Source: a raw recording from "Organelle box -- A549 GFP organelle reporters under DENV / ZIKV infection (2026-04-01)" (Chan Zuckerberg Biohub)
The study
Live A549 human lung adenocarcinoma cells, each well carrying one GFP-tagged organelle marker (SEC61B, TOMM20, EEA1 or CLTA), were imaged in 3D on a spinning-disk confocal in uninfected, Dengue-virus-infected and Zika-virus-infected wells.

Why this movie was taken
It is one field of many in a collection recording organelles and cell form over time with and without virus; it was not chosen for what it shows. This is a Zika well. Left panel: GFP-TOMM20, marking the mitochondrial outer membrane, as a maximum projection that may not span the full cell depth (gamma 0.7, fixed contrast; the brightest parts can saturate). Right panel: label-free phase of the same field, one plane only, reconstructed from brightfield. Scale 0.352 µm per pixel. Only 4 frames, at 0, 6, 12 and 18 h after the first frame; filming began a few hours after virus was added, exact delay and dose not given. No channel reports which cells are infected. Cells can move, divide or detach unseen between frames. Bleaching, drift and focus are uncorrected.

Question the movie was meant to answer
Do the mitochondrial network and the cells' shape, number or attachment change over 18 h in a Zika-exposed well, and if so, how and in which cells?

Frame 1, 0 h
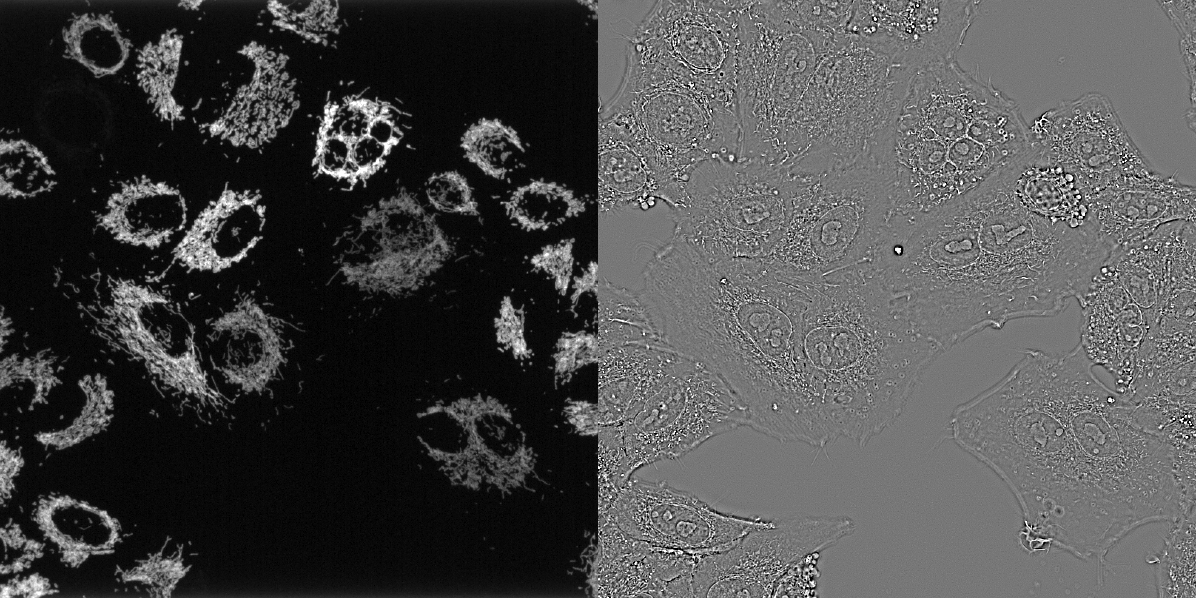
These A549 lung epithelial cells keep their mitochondria as a dynamic network, which fusion (mitofusins, OPA1) and DRP1-driven fission constantly remodel while motors carry the organelles along microtubules. GFP-TOMM20, a receptor subunit of the outer-membrane import complex, outlines that network but does not report membrane potential or respiration. Zika replicates on remodelled ER, which contacts mitochondria, and in other work flaviviruses have either fragmented or elongated mitochondria depending on virus and cell type (discussed in PMC7785723). The well therefore tests whether network form, and then spreading and adhesion, shift as infection proceeds.

At this first time point most cells look well attached: they are flat, with thin broad lamellae, intact nuclei and prominent nucleoli, in patches bordering open substrate. Their mitochondria gather around the nucleus, leaving much of the outer cytoplasm sparse. Neighbours already differ: some hold long, aligned filaments reaching outward, others densely packed short tubules. TOMM20 brightness also varies, probably from unequal reporter expression; one large-nucleus cell at upper left is almost unlabelled, so its mitochondria are barely readable. One bright cell wraps mitochondria around several nuclei or nuclear lobes. One compact, granular cell is poorly spread but keeps a small, intact mitochondrial ring; stress, weak attachment or recent division all fit. Virus was added hours earlier, so this is not a pre-infection baseline, and neither oddity can be assigned to Zika: multinucleate and compact granular cells also occur in this study's uninfected wells or in uninfected cancer lines generally.

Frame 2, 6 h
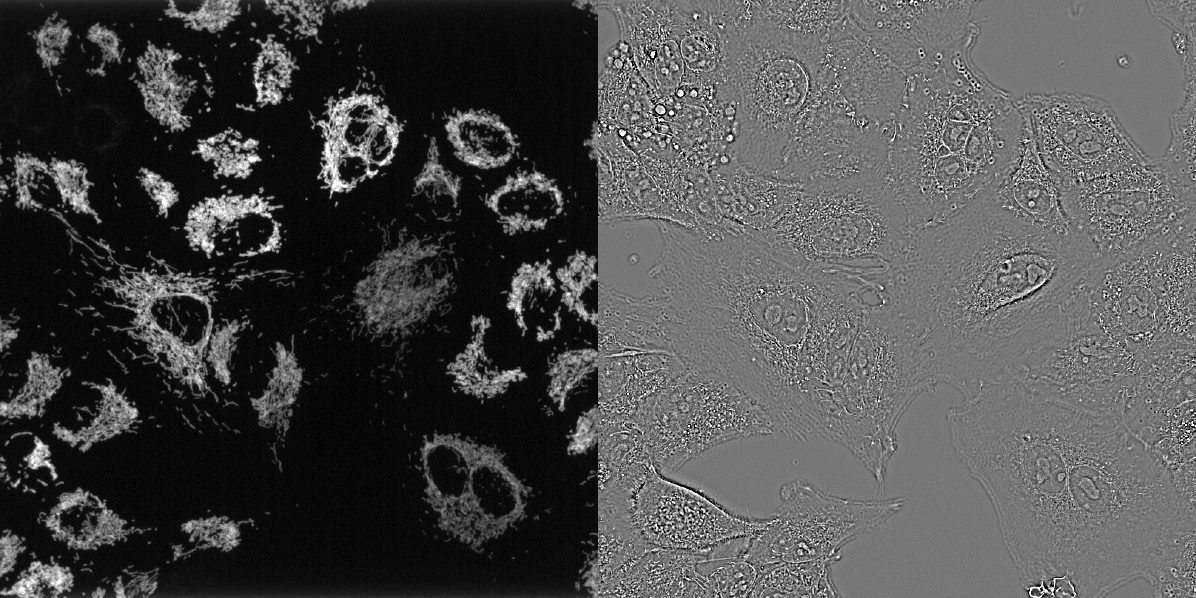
The patch stays attached, divides and remodels without converging on one mitochondrial form. The long-filament cell extends its network further, sending thin tubules into its lamella, probably along microtubules. Its neighbour has probably divided: where one mitochondrial ring surrounded one nucleus, two narrow nuclei now lie side by side, each with a mitochondrial mass on its outer flank. Another cell at upper left has probably divided too, its single ring replaced by two smaller masses beside two nuclei. Cells in this Zika-exposed well are therefore still completing the cell cycle. Just above the long-filament cell, mitochondria form short, thick, clumped pieces, while the multinucleate cell keeps long filaments and its nuclei. The broad binucleate cell now encloses both nuclei in tighter mitochondrial rings. Spreading and migration have partly closed the central gap.

The compact granular cell has flattened into a tapered cell with a small, spiky network, so it was not lost from the substrate.

The clearest possible stress is in the upper-left cluster, where large round refractile bodies, only a few before, have multiplied. They sit mainly in cells whose TOMM20 reporter is barely detectable, so this field cannot say what the mitochondria around them are doing; the small masses nearby belong to other cells. The bodies could be vacuoles or lipid droplets; Zika can drive ER-derived vacuolation in other cells (reviewed in PMC6971992), but without an infection marker this remains a guess.

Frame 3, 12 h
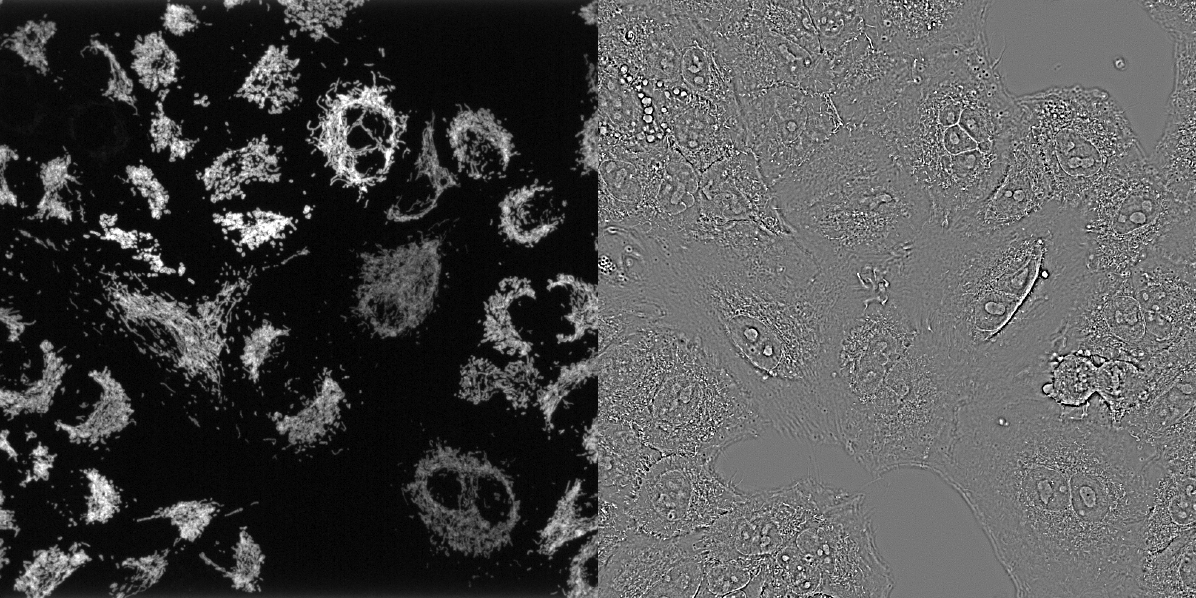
Mitochondrial form is now diverging more sharply between neighbours. In a group of upper-central cells, short tubules have given way to separate, swollen-looking beads, many with TOMM20 outlining a hollow centre. This suggests that fission is outpacing fusion, probably with swelling or curling into small rings. Such beads are not a signature of infection: some cells in an uninfected well of this study look much the same at this hour, so stress, Zika or ordinary variation could each explain them. The long-filament cell still holds tubules, although its ring around the nucleus has become oblique bundles with more loose pieces, and the multinucleate cell also keeps long strands. Fragmentation is therefore local rather than field-wide.

Most cells remain spread, and the left and lower gaps have narrowed. On the right, one previously flat cell is in late division: it has rounded into two lobes joined at a cleavage furrow, and its mitochondria, now short scattered pieces, are shared between both lobes. Fission during mitosis normally breaks up the network so that each daughter inherits part of it, so fragmentation here reflects division rather than injury.

The refractile bodies in the upper-left cluster persist and have gathered along the border between two barely labelled cells, without spreading to their brighter neighbours.

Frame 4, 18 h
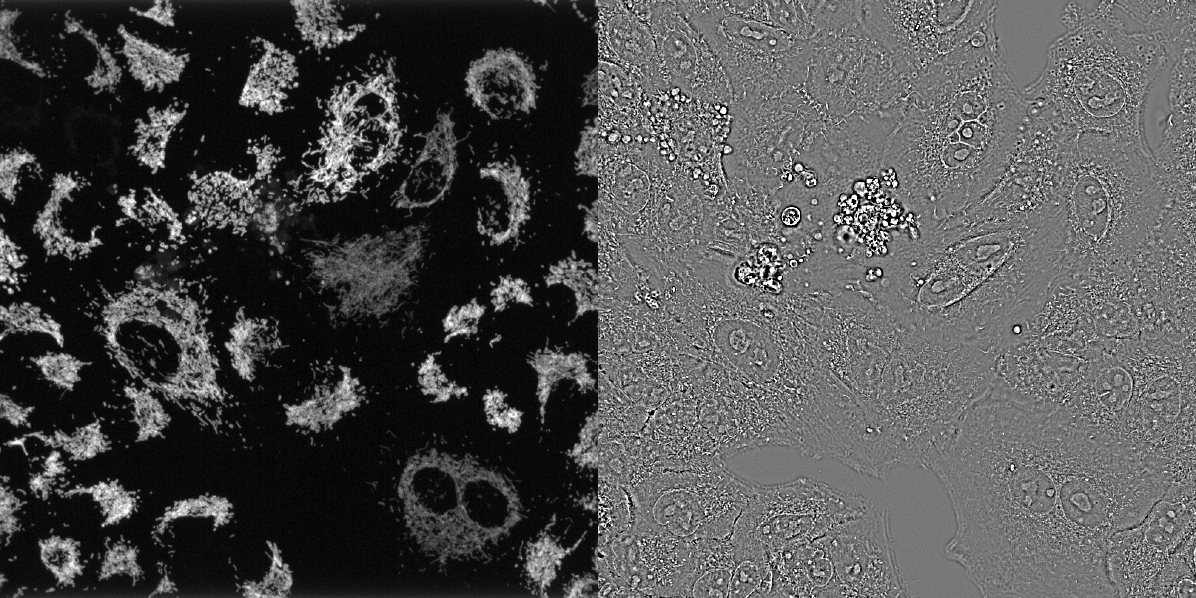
Cell death has now appeared, in the neighbourhood where mitochondria were most fragmented. Two clusters of refractile, blebbed bodies sit among the upper-central cells, close to where two bright, beaded networks have been lost; blurred TOMM20 masses, haze and scattered fragments remain, and one detached round body encloses a knot of bright mitochondria. These look like apoptotic remains, and those two cells probably died, though the 6 h gap hides the sequence. Fragmentation often accompanies apoptosis, but Zika, another stress or ordinary turnover could be the trigger.

Beading was not uniformly fatal: other cells in this group survive with short, less swollen pieces. The long-filament cell has reorganised around a clear nuclear oval, with shorter tubules and less reach, while the multinucleate and binucleate cells persist.

On the right, the furrowed cell has finished dividing: flat cells with compact mitochondrial masses and intact nuclei lie in its place. At upper left the refractile bodies have spread across more of the barely labelled cells, which stay flat and attached, so their build-up has not so far led to detachment. Elsewhere cells stay attached and keep closing gaps.

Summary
A549 cells keep their mitochondria as a network set by the balance of fusion and fission and by transport along microtubules. GFP-TOMM20 reports the form of that network, not its function. At 0 h most cells were flat and attached, and neighbours already ranged from long filaments to packed short tubules. By 6 h the long-filament cell had extended tubules into its lamella, cells just above it held short clumps, and at least two cells had probably divided. At 12 h mitochondria in that upper-central group were bright, swollen-looking beads, many apparently hollow, suggesting that fission outpaced fusion, probably with swelling or curling; on the right a cell was caught in late division, its mitochondria shared between both lobes. By 18 h two of the beaded networks had been replaced by blurred masses and fragments beside blebbed remains, so probably two cells had died. The multinucleate and lower-right binucleate cells kept networks and stayed attached. Meanwhile spreading, migration and division shrank the open substrate from roughly a fifth of the field to less than a tenth, so the population kept growing around a local loss.

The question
The movie answers this partly. Mitochondria change in some cells: beading in the upper-central group is clearest at 12 h, and probable death follows there at 18 h. The long-filament cell extends at 6 h, bundles at 12 h and has shorter tubules at 18 h. Most cells stay attached throughout. Cell number probably rises despite the deaths, although migration and cells crossing the field edge prevent a firm count. Whether Zika caused any of this cannot be answered: no channel identifies infected cells, and the first frame is not pre-infection. Comparison fields argue for caution. Two fields of an uninfected well also filled their gaps, divided and held cells with hollow mitochondrial beads. Large blebbed remains like these did not appear in them, nor in three other Zika fields, so the deaths are a local event here rather than a consistent effect. In other work, A549 layers given enough Zika began to round and loosen about 24 h after infection (PMC9431523), so these deaths are not too early to be viral, but the general rounding is absent. The 6 h spacing also hides most individual divisions and deaths.

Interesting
1. Beading seems to precede shape collapse: at 12 h the cells in this group still look spread, yet blebbed remains lie there at 18 h. Because some neighbours survived, and uninfected cells show similar beads without death nearby, beading alone is probably a reversible or ordinary state that does not commit a cell to die. Confidence is moderate for the order, low for any causal link. Faster imaging with membrane-potential and caspase reporters, then viral antigen staining, would test this; matching death to TOMM20 level would check reporter toxicity.

2. Many mitochondrial masses form compact caps on one side of the nucleus, and neighbouring cells often carry mirror-image caps. Caps are present at 0 h and in uninfected wells, so virus is not needed. Some mirror pairs are probably recent daughters, whose mitochondria were parted at division; crowding or cell polarity could maintain the rest. Confidence is moderate for the pattern, low for the cause. Centrosome and ER labels with frequent imaging through division would separate these.

3. Refractile bodies at upper left multiply by 6 h, persist at 12 h and spread further by 18 h, mainly in cells with almost no visible reporter. They could be lipid droplets, vacuoles or debris, and low TOMM20 expression may be a coincidence or mark a distinct cell state. Confidence is high for the build-up, low for identity. Lipid and endolysosomal dyes with phase z-stacks, and an untagged mitochondrial dye, would settle this.

